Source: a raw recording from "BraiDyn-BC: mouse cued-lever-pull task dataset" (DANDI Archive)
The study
Mice expressing the calcium indicator GCaMP6s in excitatory neurons were imaged across the dorsal cortex while learning, over 15 sessions, to pull a lever after a tone for water. They were also imaged at rest and, after training, under anaesthesia with sensory stimuli. The collection was made to relate cortex-wide activity to movement and learning.

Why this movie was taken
It is a resting-state recording after training day 1, in an awake, satiated, head-fixed female (VGluT1-Cre::Ai162, 195 days old). There are no tones or rewards; the lever is free. Olfactory bulbs are at top, visual cortex at bottom, left hemisphere on the left. Left panel: blue-excited fluorescence. Right panel: blue minus violet dF/F, brighter meaning more active, against each pixel's 25th percentile in this clip (-6.4% to +47.4%). It shows population activity, not single cells; some blood-flow signal remains on vessels. 199 frames, 0 to 59.4 s, about 0.3 s each (9 raw frames averaged), so faster changes are blurred. No spatial scale. Lever-pull bouts start at 0.0, 2.4, 7.6, 12.6, 16.7, 20.7, 25.2, 27.6, 32.7, 36.8, 38.4, 43.1, 47.7, 51.6, 53.0 and 56.0 s; lick contacts near 0.2, 12.6, 20.8, 37.0, 47.7, 53.2 and 56.1 s. The clip was not chosen for its content.

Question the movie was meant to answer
Does cortical activity change over the minute, where, and does any change relate to the animal's spontaneous movements?

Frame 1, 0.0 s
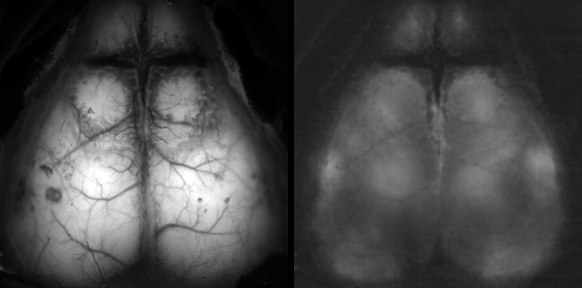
The system is the dorsal cortex of an awake mouse, both hemispheres, from the olfactory bulbs through frontal motor and somatosensory areas to visual cortex, with retrosplenial cortex along the midline. Excitatory neurons carry GCaMP6s, which brightens when spiking and synaptic input let calcium in; each point sums many cell bodies and much neuropil. The indicator decays over roughly a second, so brief bursts leave a lingering trace. In other mouse recordings, callosal and shared thalamic inputs keep the hemispheres largely symmetrical, while movement and arousal raise activity over wide areas. Here, with no tone or reward, the test is whether self-generated lever pulls and licks accompany such changes.

The cortex starts moderately active and patterned. Calcium is raised in matching territories on both sides: frontal motor cortex, a rounded patch probably covering limb somatosensory cortex, a stronger lateral patch, perhaps face or secondary somatosensory cortex, and posterior visual cortex. Medial posterior cortex, likely including retrosplenial, is quieter. A lever bout begins now and a lick contact falls at 0.2 s, so the sensorimotor pattern fits movement, but without an earlier frame it could equally be ongoing activity. The bright midline strip follows the venous sinus and probably reflects residual blood signal.

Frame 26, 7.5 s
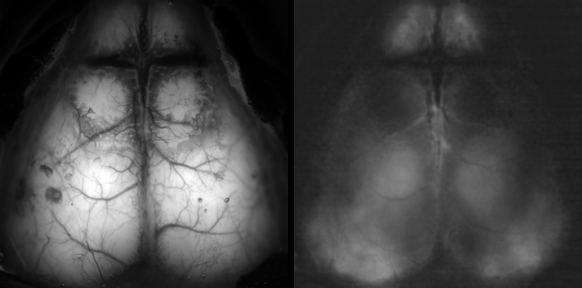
Frontal motor cortex falls quiet within about 1.5 s while limb somatosensory cortex takes over, so activity shifts backward rather than the whole cortex rising or falling together. The lateral frontal areas and both lateral patches lose most of their calcium signal by 1.2 to 1.5 s, while the left limb patch climbs to about 25% above baseline and the right holds near 20%. The early loss fits the end of a brief orofacial burst around the 0.2 s lick, which supports a face or mouth identity for those patches, though one lick cannot prove it.

The limb patches ease at 2.4 s, then stay strong through the long lever bout from 2.4 to 6.2 s, when the load sensor records nearly three times the session's average body movement. They fall by more than half by 6.9 s, soon after the bout ends, so limb feedback or movement-related drive probably sustains them. Frontal cortex stays near baseline throughout, so this bout brings no obvious frontal rise.

The olfactory bulbs peak near 4.8 s and drop with the limb patches, perhaps with altered sniffing. A right lateral focus flares near 4.5 and again near 6.3 s. Visual cortex brightens on both sides by 7.5 s, too close to the 7.6 s bout to order; vessels also turn bright, so blood flow contributes near the midline.

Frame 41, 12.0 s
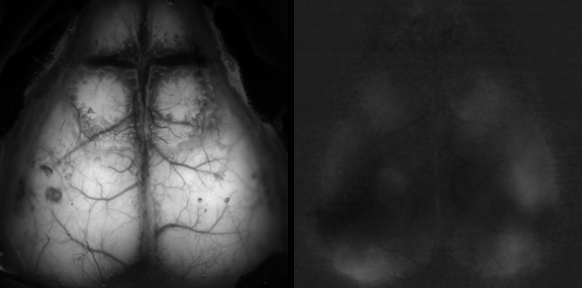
The cortex passes from a broad active state to near silence as the mouse stops moving, then weakly restarts in different areas. During the 7.6 to 8.9 s lever bout, the limb somatosensory patches, visual cortex and surrounding parietal tissue stay active on both sides, and the olfactory bulbs rise again, strongest at 8.4 to 9.0 s. Limb feedback, arousal and sniffing could all contribute, but the rise was already under way before the bout. The signal then collapses between 9.0 and 10.5 s, the bulbs losing about three-quarters of theirs within 0.6 s. The load sensor shows body movement dropping from twice the session average to a fifth of it at the same time, so a loss of movement-related drive is the likely cause.

From 10.8 s both lateral patches and frontal motor cortex brighten by a few percent while limb cortex stays low, reversing the earlier balance. They fade at 11.7 s and return at 12.0 s, when the lateral signal is stronger on the right. This precedes the 12.6 s bout and lick, so it could reflect orofacial preparation or unrecorded whisking. Visual cortex stays focally active throughout, most clearly on the left, which argues against a uniform shutdown.

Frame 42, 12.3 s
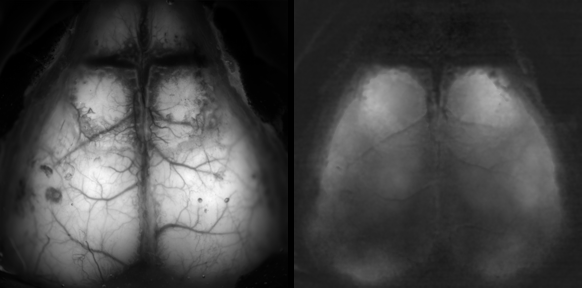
Excitatory neurons in frontal cortex fire in a sudden, nearly synchronous burst on both sides, turning the weak brightening seen since 11.4 s into the dominant signal within one 0.3 s step. Calcium rises most in the anterolateral frontal areas, probably secondary motor cortex including the region that in other mice prepares licking. It rises less along the lateral orofacial territories and in limb sensorimotor cortex, where the left patch stands out more. Visual cortex changes little and the olfactory bulbs stay low, so this is a frontally weighted recruitment rather than a uniform arousal rise.

The speed favours neuronal calcium over blood flow, which usually lags by about a second, and vessels remain dark against the brightened tissue. The surge falls just before the 12.6 s lever bout and lick, consistent with a motor command or preparation, though averaging and unrecorded face movement leave the order uncertain. The 2.4 s bout, with no lick, lacked such a frontal rise, hinting at a link to licking.

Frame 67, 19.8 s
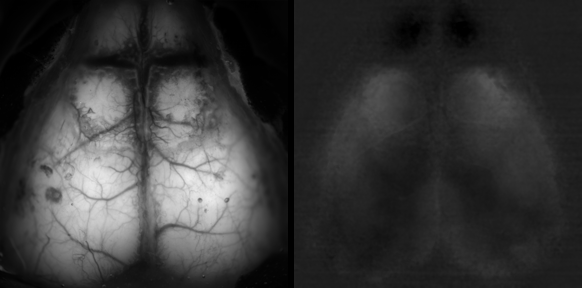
Frontal cortex peaks as the 12.6 s lever bout and lick begin, about 36% above baseline, and activity again passes to limb and visual cortex before settling. By 13.5 s frontal motor cortex has lost its burst, while both limb somatosensory patches, the olfactory bulbs and especially visual cortex are active. At 14.7 s the frontal and lateral territories that had fired drop well below baseline. This could be reduced firing after the burst, but delayed, incompletely corrected blood inflow could also darken them.

At 16.8 s, just after the 16.7 s bout begins, frontal and lateral cortex rise together to about 10 to 13% on both sides, and the limb patches follow at 17.1 to 17.4 s as frontal signal fades. No lick is recorded, so frontal recruitment does not require licking; limb feedback probably contributes to the later phase. By 18.6 s mainly a weak left limb focus remains.

The bulbs, intermittently active from 13.5 to 18.6 s, fall below baseline by 19.8 s as anterolateral frontal cortex climbs to about 9%, a rise that began near 18.9 s. It precedes the 20.7 s bout and 20.8 s lick, suggesting preparation or an unrecorded change in face movement or breathing.

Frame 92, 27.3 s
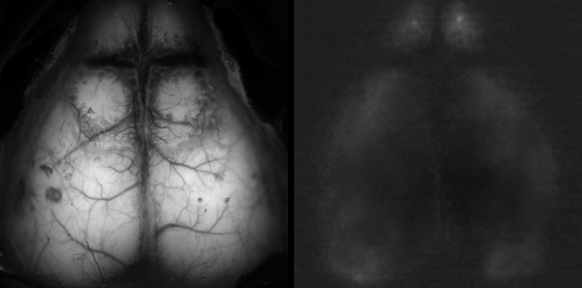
The cortex runs its frontal-to-posterior sequence twice more, each time around a lever bout. At 21.0 s, just after the 20.7 s bout and 20.8 s lick, excitatory neurons are active across frontal, lateral orofacial and limb areas on both sides; the bright midline vessels add blood or motion signal there. By 22.2 s, as this long bout ends, frontal cortex is quiet while limb somatosensory cortex, visual cortex and the olfactory bulbs are strongly active, and by 23.4 s nearly everything has subsided.

Frontal and lateral cortex rise again at 24.9 s, with vessels dark against the tissue, and burst to about 40% above baseline at 25.2 s as a very brief bout begins. Limb cortex joins at about 20%, and at 25.5 s it matches the fading frontal signal. By 26.1 s frontal cortex has dropped to baseline and weak focal limb activity remains, probably partly limb feedback. This bout again has no recorded lick, so frontal recruitment may reflect pull preparation, arousal or unrecorded face movement rather than licking itself. At 27.3 s, before the 27.6 s bout, anterolateral frontal cortex is only faintly active, so the lead before a bout varies.

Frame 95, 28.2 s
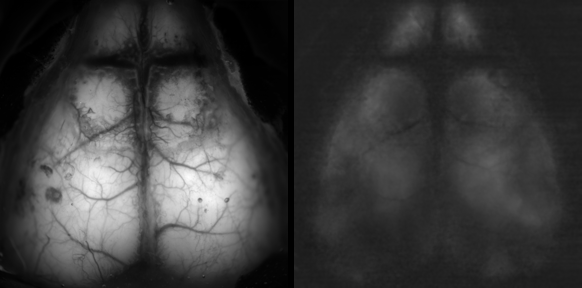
Excitatory neurons in frontal cortex on both sides are recruited abruptly as the 27.6 s lever bout begins, from near quiet to the strongest frontal signal so far within one 0.3 s step, reaching the top of the display range. Anterolateral motor cortex leads, with weaker activation along the lateral and limb areas and little in posterior cortex. By 28.2 s most of it has gone, leaving faint limb somatosensory patches, the right one extending posterolaterally, so the frontal-to-limb shift repeats in under a second.

The vessels and midline edges also flash bright, which fits slight brain motion, but the uncorrected fluorescence jumps at least as far, so the broad tissue burst is not made by the blood correction. Its very fast fall is probably hastened by blood inflow darkening the tissue over the next second. The bulbs dim slightly at the peak and recover by 28.2 s, perhaps with breathing.

With no recorded lick here, frontal bursts fit pull initiation, arousal or face movement better than licking alone. In other mice, many neurons in the mouth and face field of anterolateral motor cortex change their firing during both spontaneous licking and forelimb pulling (PMC10255067).

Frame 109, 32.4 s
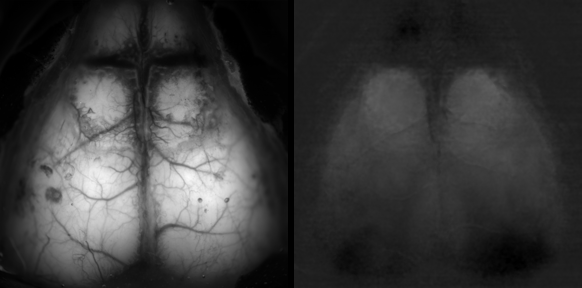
Frontal cortex falls silent after its burst, recovers, and then fires again abruptly without any lever bout. By 28.8 s the frontal and lateral orofacial territories sit well below baseline on both sides, recovering by 30.3 s. This repeats the 14.7 s dip, and its timing after the burst fits reduced firing, delayed blood inflow that was incompletely corrected, or both. The olfactory bulbs stay active, so the dip is not global. At 30.9 s small, weak paired foci appear in probable limb or trunk somatosensory cortex.

At 31.2 s excitatory neurons in frontal cortex jump to about 30% above baseline within one 0.3 s step, with the lateral territories near 20% and medial posterior, probably retrosplenial, cortex rising slightly. No bout or lick begins and body movement is only a third of the session average, so a frontal burst does not need a pull; face movement, arousal or spontaneous synchrony could drive it. Limb cortex barely joins. By 31.8 s the burst has mostly faded and the bulbs and visual cortex lie below baseline; by 32.1 s frontal cortex is quiet.

At 32.4 s it rises afresh to about 11%, with visual cortex still suppressed, more on the right. With vessels dark against the tissue, this brief rise before the lick-free 32.7 s bout fits preparation or arousal.

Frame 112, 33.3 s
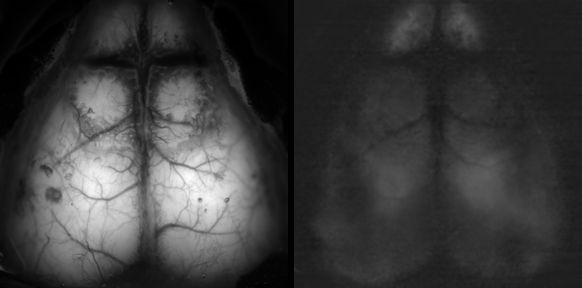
Excitatory neurons turn a brief frontal rise, visible for one step at 32.4 s, into a cortex-wide burst as the lick-free 32.7 s lever bout begins, and activity then narrows to limb cortex within about 0.6 s. At 32.7 s calcium is highest in frontal motor cortex on both sides, about 36% above baseline. It also spreads through lateral orofacial, limb and medial cortex, sparing much of visual cortex, most clearly on the right. The short lead is compatible with preparation or arousal, while the broad peak suggests movement-related drive joining in. Vessels flash bright, so some motion or blood signal is present along them, but the broad tissue rise is also present in the uncorrected fluorescence.

By 33.0 s right limb and posterolateral cortex rival frontal cortex; by 33.3 s paired limb patches remain, stronger on the right, while the bout is still in progress, so limb feedback probably helps sustain them. Vessels are dark again, favouring neuronal calcium there. Visual cortex has recovered from its suppression. The olfactory bulbs brighten as frontal cortex quiets, perhaps because renewed sniffing drives mitral and tufted cells.

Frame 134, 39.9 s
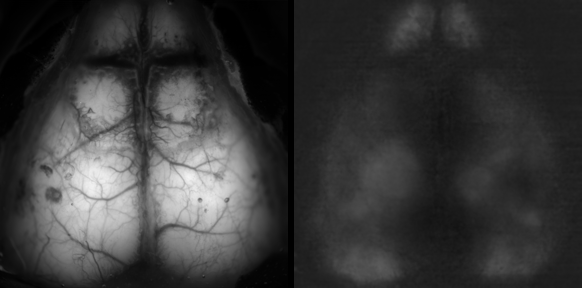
Excitatory activity falls across most of the cortex after the 32.7 s burst, then returns around two lever bouts. By 34.5 s frontal, lateral and limb areas are below baseline while the olfactory bulbs stay active. This dip is wider than the earlier frontal ones, and reduced firing or delayed, imperfectly corrected blood inflow could explain it. By 35.4 s the bulbs have dropped too.

From 35.7 to 36.6 s anterolateral frontal cortex holds a slight rise of 3 to 4% while visual cortex is suppressed, more on the right. As the brief 36.8 s bout and 37.0 s lick occur, frontal and lateral cortex climb to nearly 20% by 37.2 s, with limb and visual cortex joining; bright midline vessels add blood or motion signal. This is weaker than the lick-free bursts at 27.6 and 32.7 s, so a lick does not make a burst larger. By 37.8 s limb, visual and right posterolateral cortex and the bulbs dominate.

During the lick-free bout from 38.4 to 39.9 s, frontal cortex rises only to about 9%, while limb patches, visual cortex and the bulbs are active, so a long pull brings a weak frontal and a strong limb response. By 39.9 s limb patches, stronger on the left, remain with visual cortex and the bulbs, and medial posterior cortex is quiet.

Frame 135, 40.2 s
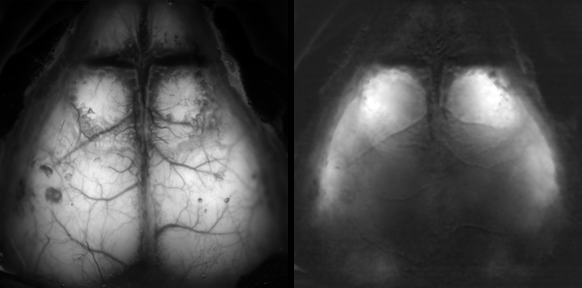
Excitatory neurons in frontal motor cortex and the lateral, probably orofacial, territories fire together on both sides, replacing the limb-visual pattern within one 0.3 s step. Frontal calcium jumps from about 3 to 44% above baseline, highest anterolaterally and continuing down both lateral margins. The limb patches do not rise with it and lose their prominence, visual cortex fades to weak foci, and medial posterior cortex stays quiet.

No lever bout starts here and no lick is recorded: the last bout ended at 39.9 s and the next is at 43.1 s, and body movement is well below the session average. Like the 31.2 s burst, this shows that frontal recruitment does not require a new pull, although release of the lever just before could contribute. The strong lateral component and weak limb component make an unrecorded face movement, such as whisking or jaw movement, a good guess; arousal or spontaneous synchrony remains possible.

The speed and regional pattern favour neuronal calcium over blood flow; fine vessel edges suggest slight brain motion. The olfactory bulbs lose signal faster than GCaMP6s usually decays, so their drop may be partly motion or blood-correction artefact as well as altered breathing.

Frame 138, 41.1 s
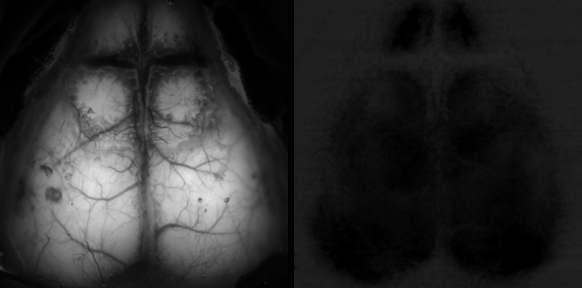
The cortex shuts down after its frontal and orofacial burst without the limb and visual activity that followed most earlier bursts. Calcium roughly halves by 40.5 s, and by 40.8 s only faint anterolateral frontal and lateral foci remain on both sides. Visual cortex and the olfactory bulbs fall below baseline first; by 41.1 s almost all of dorsal cortex has joined them.

No lever bout or lick begins here, so the missing limb phase supports the idea that limb patches after bouts partly reflect pulling and its feedback, although paired limb foci did appear without a bout at 30.9 s. The burst itself still fits a brief face movement or arousal change.

The bilateral fall probably reflects broadly reduced firing, perhaps from a lapse in arousal or sensory drive. It outpaces usual GCaMP6s decay, so blood-correction error may deepen it. The bulbs' continued decline makes motion alone a poor explanation for their 40.2 s drop; weaker sniffing is possible.

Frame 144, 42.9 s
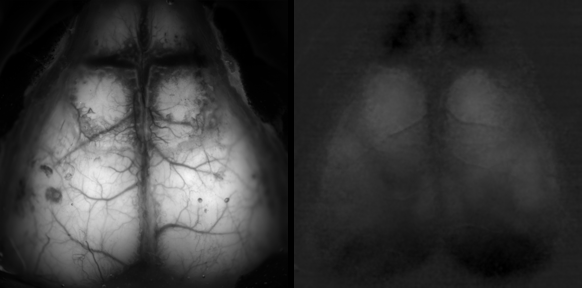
Cortical activity returns from the near-silence in stages, starting at the back and ending as a frontal build-up before the 43.1 s lever bout. After a faint right parietal rise at 41.4 s, posterolateral, probably higher visual, cortex brightens by 41.7 s, more on the left. By 42.0–42.3 s the lateral patches, stronger on the right, and then frontal cortex have joined, while a central somatosensory or parietal territory stays low on both sides. This back-to-front order reverses the usual sequence, so a frontal command is unlikely to have started the recovery; returning arousal or a spontaneous wave spreading through cortical connections is a guess.

Activity sags at 42.6 s. At 42.9 s excitatory neurons in frontal cortex dominate while visual cortex is suppressed, more on the right, as at 32.4 and 36.6 s. With vessels dark and no lick recorded here, pull preparation or arousal fits again. The olfactory bulbs stay below baseline throughout, so they do not share this recovery.

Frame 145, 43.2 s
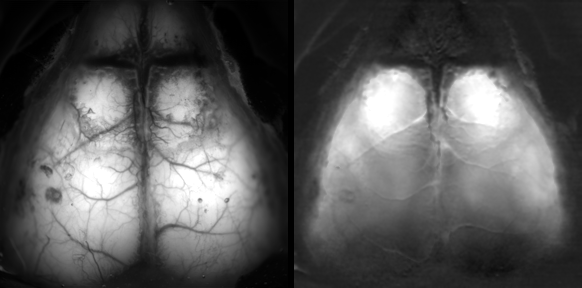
Excitatory neurons in frontal motor cortex turn the weak build-up into an intense bilateral burst as the brief 43.1 s lever bout begins. Within one 0.3 s step, calcium rises most in anterolateral frontal cortex, reaching the top of the display range, and strongly along both lateral, probably orofacial, territories. Limb somatosensory cortex rises at the same moment, to about half the frontal level, and medial cortex less, while visual cortex remains low, darkest on the right.

This resembles the 32.7 s burst, again without a recorded lick. The earlier rise supports pull preparation or arousal, with movement-related drive probably adding to the peak. The lateral component suggests unrecorded face movement joins the pull, and the limb component, already strong, shows that limb cortex is recruited with the pull rather than only after it.

Major vessels switch from dark to bright and fine vessel edges appear, which fits slight brain motion, but the uncorrected fluorescence rises at least as much, so the regional burst reflects real firing. The olfactory bulbs move back toward baseline, but their vessel texture makes renewed sniffing uncertain.

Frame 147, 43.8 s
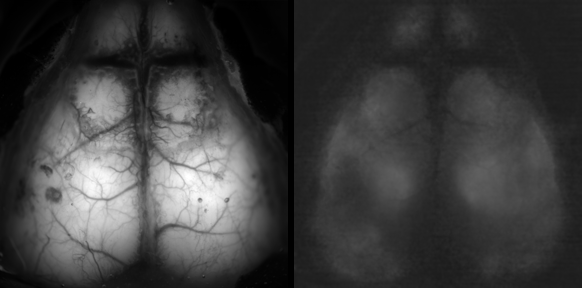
Excitatory neurons in frontal motor cortex end their burst within about 0.6 s, and the balance of activity shifts back to limb somatosensory cortex. Frontal calcium has roughly halved by 43.5 s and is faint by 43.8 s. The limb patches emerge mainly because they fade more slowly, which points to continued firing there rather than a clear new rise. They are the strongest signal by 43.8 s, with the right patch broader and reaching laterally.

This limb phase follows a lever bout but was missing after the 31.2 and 40.2 s bursts without one, which strengthens the case for pull-related drive or limb feedback. With so few events, and weak foci seen without a bout at 30.9 s, that remains a guess.

Visual cortex recovers from its suppression, and the olfactory bulbs brighten as frontal cortex quiets, perhaps with renewed sniffing. Vessels return to dark, so the remaining pattern is probably neuronal; blood inflow building up after the burst probably makes the frontal fall look faster than the indicator alone would.

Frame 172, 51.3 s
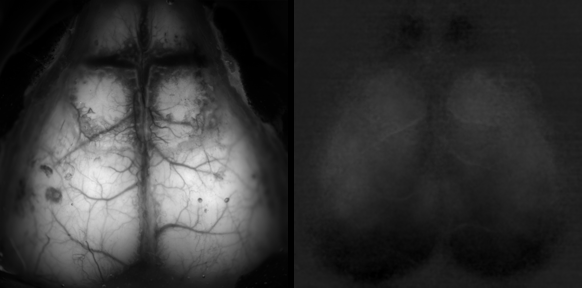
The cortex quietens as the mouse becomes still, and for about a second medial posterior cortex, rather than sensorimotor cortex, is most active. After the limb phase ends, only the olfactory bulbs stay strong at 45.0 s. At 46.2 s two bands, probably retrosplenial cortex, brighten beside the midline sinus while limb cortex lies slightly below baseline; they remain at 47.4 s. In other mice, retrosplenial activity can oppose sensorimotor activity during quiet rest, and the load sensor here reads only a tenth of the session average, which supports a pause in movement.

Frontal and lateral cortex rise briefly to 7 or 8% at 47.1 s and sag before the 47.7 s bout and lick, so no steady build-up leads into it. During the bout, which lasts to 49.0 s, frontal and lateral cortex reach only about 17% at 48.0 s with bright midline vessels, then limb patches peak near 18% at 48.3 s and visual cortex follows. By 48.9 s limb and visual cortex remain active and frontal cortex is back at baseline, matching earlier post-bout phases. At 50.1 s frontal, limb, lateral and bulb activity rises weakly without a new bout.

At 51.3 s modest frontal activity with strong bilateral visual suppression precedes the 51.6 s bout. Visual cortex was also low near 45 s, so its suppression does not specifically signal a pull.

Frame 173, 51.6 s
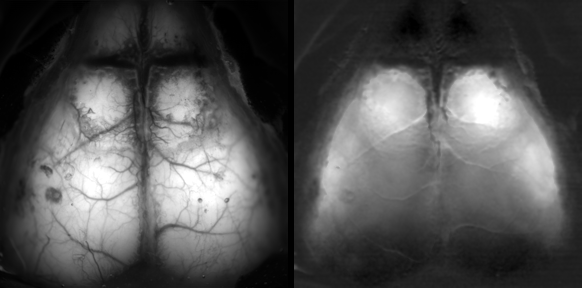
Excitatory neurons in frontal motor cortex turn the modest build-up into an intense burst on both sides as the brief 51.6 s lever bout begins. Within one 0.3 s step, calcium rises most in right anterolateral frontal cortex, where it reaches the top of the display range, and strongly along both lateral, probably orofacial, territories. Limb and parietal cortex rise only diffusely, without distinct patches. Visual cortex stays low on both sides and the olfactory bulbs stay below baseline, so this is not a uniform arousal rise.

This resembles the 43.1 s burst, again with no recorded lick, supporting pull preparation or arousal joined by movement-related drive, probably including unrecorded face movement. In training, this mouse pulls such a lever with the right forelimb; a right frontal bias is then on the same side as the pulling limb, so one-sided face movement is at least as likely an explanation as paw use. Bright vessels and rippled edges near the midline indicate slight brain motion, but the uncorrected fluorescence shows the same burst and the same right bias, so neither comes from the blood correction.

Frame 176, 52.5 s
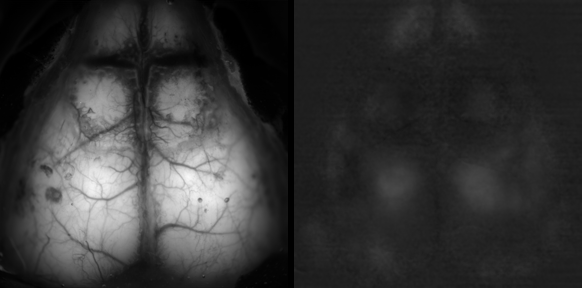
Excitatory neurons in frontal motor cortex end their burst, and limb somatosensory cortex again holds its activity longest. By 51.9 s frontal calcium has fallen on both sides while keeping a slight right bias, and the lateral, probably orofacial, territories stay strong. Both fall to about a third by 52.2 s, when paired limb patches emerge. As after 43.1 s, the patches stand out because they fade more slowly, not because of a clear new rise. At 52.5 s they dominate, the right one extending posterolaterally.

Another lick-free bout thus ends in a limb phase, adding to the case for pull-related drive or limb feedback. The olfactory bulbs climb from below baseline to slightly above it as frontal cortex quiets, perhaps with renewed sniffing, and faint visual foci return.

Bright vessels persist at 51.9 s and are gone by 52.5 s. Delayed blood inflow probably steepens the frontal fall, but the limb pattern that outlasts it, with vessels dark, is securely neuronal.

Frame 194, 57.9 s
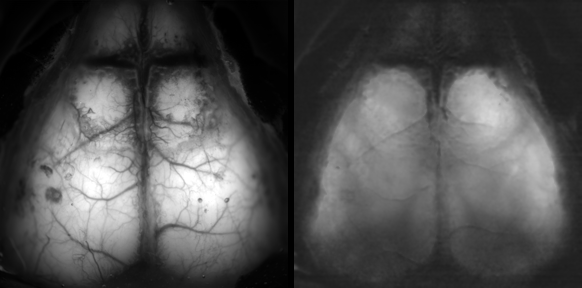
Visual cortex takes over as the cortex's dominant active region while the body is still, before frontal and orofacial cortex fire again without a new pull. At 53.4 s, after the 53.0 s bout and 53.2 s lick, frontal, limb and especially lateral orofacial areas are active on both sides. By 54.3 s these have quieted and visual cortex is bright, while the bulbs, which peaked at 54.0 s, are fading. Visual cortex strengthens to about 20% by 55.2 s, though the bulbs and lateral sensorimotor areas have dipped below baseline, so sniffing and visual activity separate. Body movement is low, so eye opening, a light change or spontaneous activity are better guesses than a body movement.

At 56.1 s, with a bout and lick, tissue rises only modestly and bright vessels indicate blood or motion signal, so neither act reliably brings a strong frontal burst. Limb and lateral areas remain weakly active at 57.0 s, and paired retrosplenial bands brighten at 57.6 s.

By 57.9 s an intense, right-biased frontal and lateral burst spreads into limb and medial cortex, sparing visual cortex. As at 31.2 and 40.2 s, no bout or lick begins, favouring unrecorded face movement, arousal or spontaneous synchrony. Dark vessels favour neuronal calcium, though rippled edges suggest some motion.

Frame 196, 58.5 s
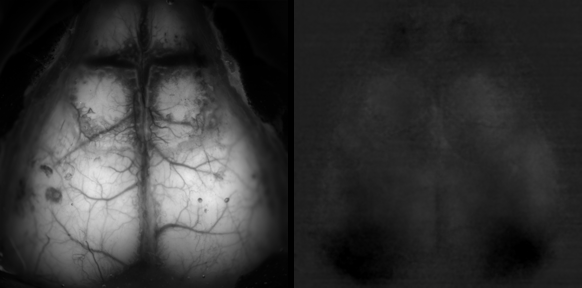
Excitatory neurons across dorsal cortex end their burst within about 0.6 s, and the limb phase that followed most pulls does not appear. Frontal and lateral orofacial calcium falls by about 40% by 58.2 s; by 58.5 s only faint traces remain, slightly stronger on the right, while limb cortex, which had joined the burst at about 20%, fades just as fast without distinct patches. No bout or lick begins here, so this repeats the 31.2 and 40.2 s bursts and strengthens the link between a lingering limb phase and pulling, though three such bursts are still little evidence.

Visual cortex falls furthest, with paired posterolateral foci near the bottom of the display range, darker on the right. The olfactory bulbs also drop slightly below baseline. Visual suppression therefore follows a burst here as well as preceding others, so it is not specific to pull preparation. Local inhibition, eye closure or reduced arousal could explain it; the blood inflow that followed the strong visual activity near 55.2 s has largely passed by now, so it is unlikely to be the main cause.

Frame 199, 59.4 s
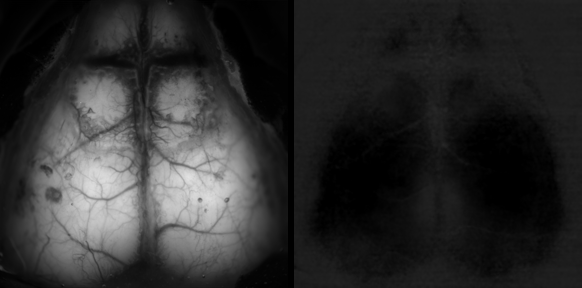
Excitatory activity falls below baseline across most of dorsal cortex, and the depression moves forward from visual into limb, parietal and lateral sensorimotor cortex. Visual cortex is lowest on both sides at 58.8 s, then partly recovers as the sensorimotor territories approach the bottom of the display range by 59.1 to 59.4 s. Paired anterolateral frontal foci outlast the burst until 59.1 s, then fade. Medial posterior, probably retrosplenial, cortex regains some signal by 59.4 s, as at 46.2 s, and low body movement on the load sensor fits a pause. Firing probably drops widely. Unlike the dips after pull-related bursts, this trough comes without a blood-related darkening of limb cortex at 59.1 to 59.4 s, so delayed inflow explains little of it there; imperfect correction could still deepen it.

No limb phase appears, again matching the absence of a recorded pull. Over the minute, cortical activity clearly changes: frontal bursts often accompany pulls, and limb activity often follows, but both can occur without one. Unrecorded face movement, arousal and spontaneous synchrony therefore remain likely contributors.

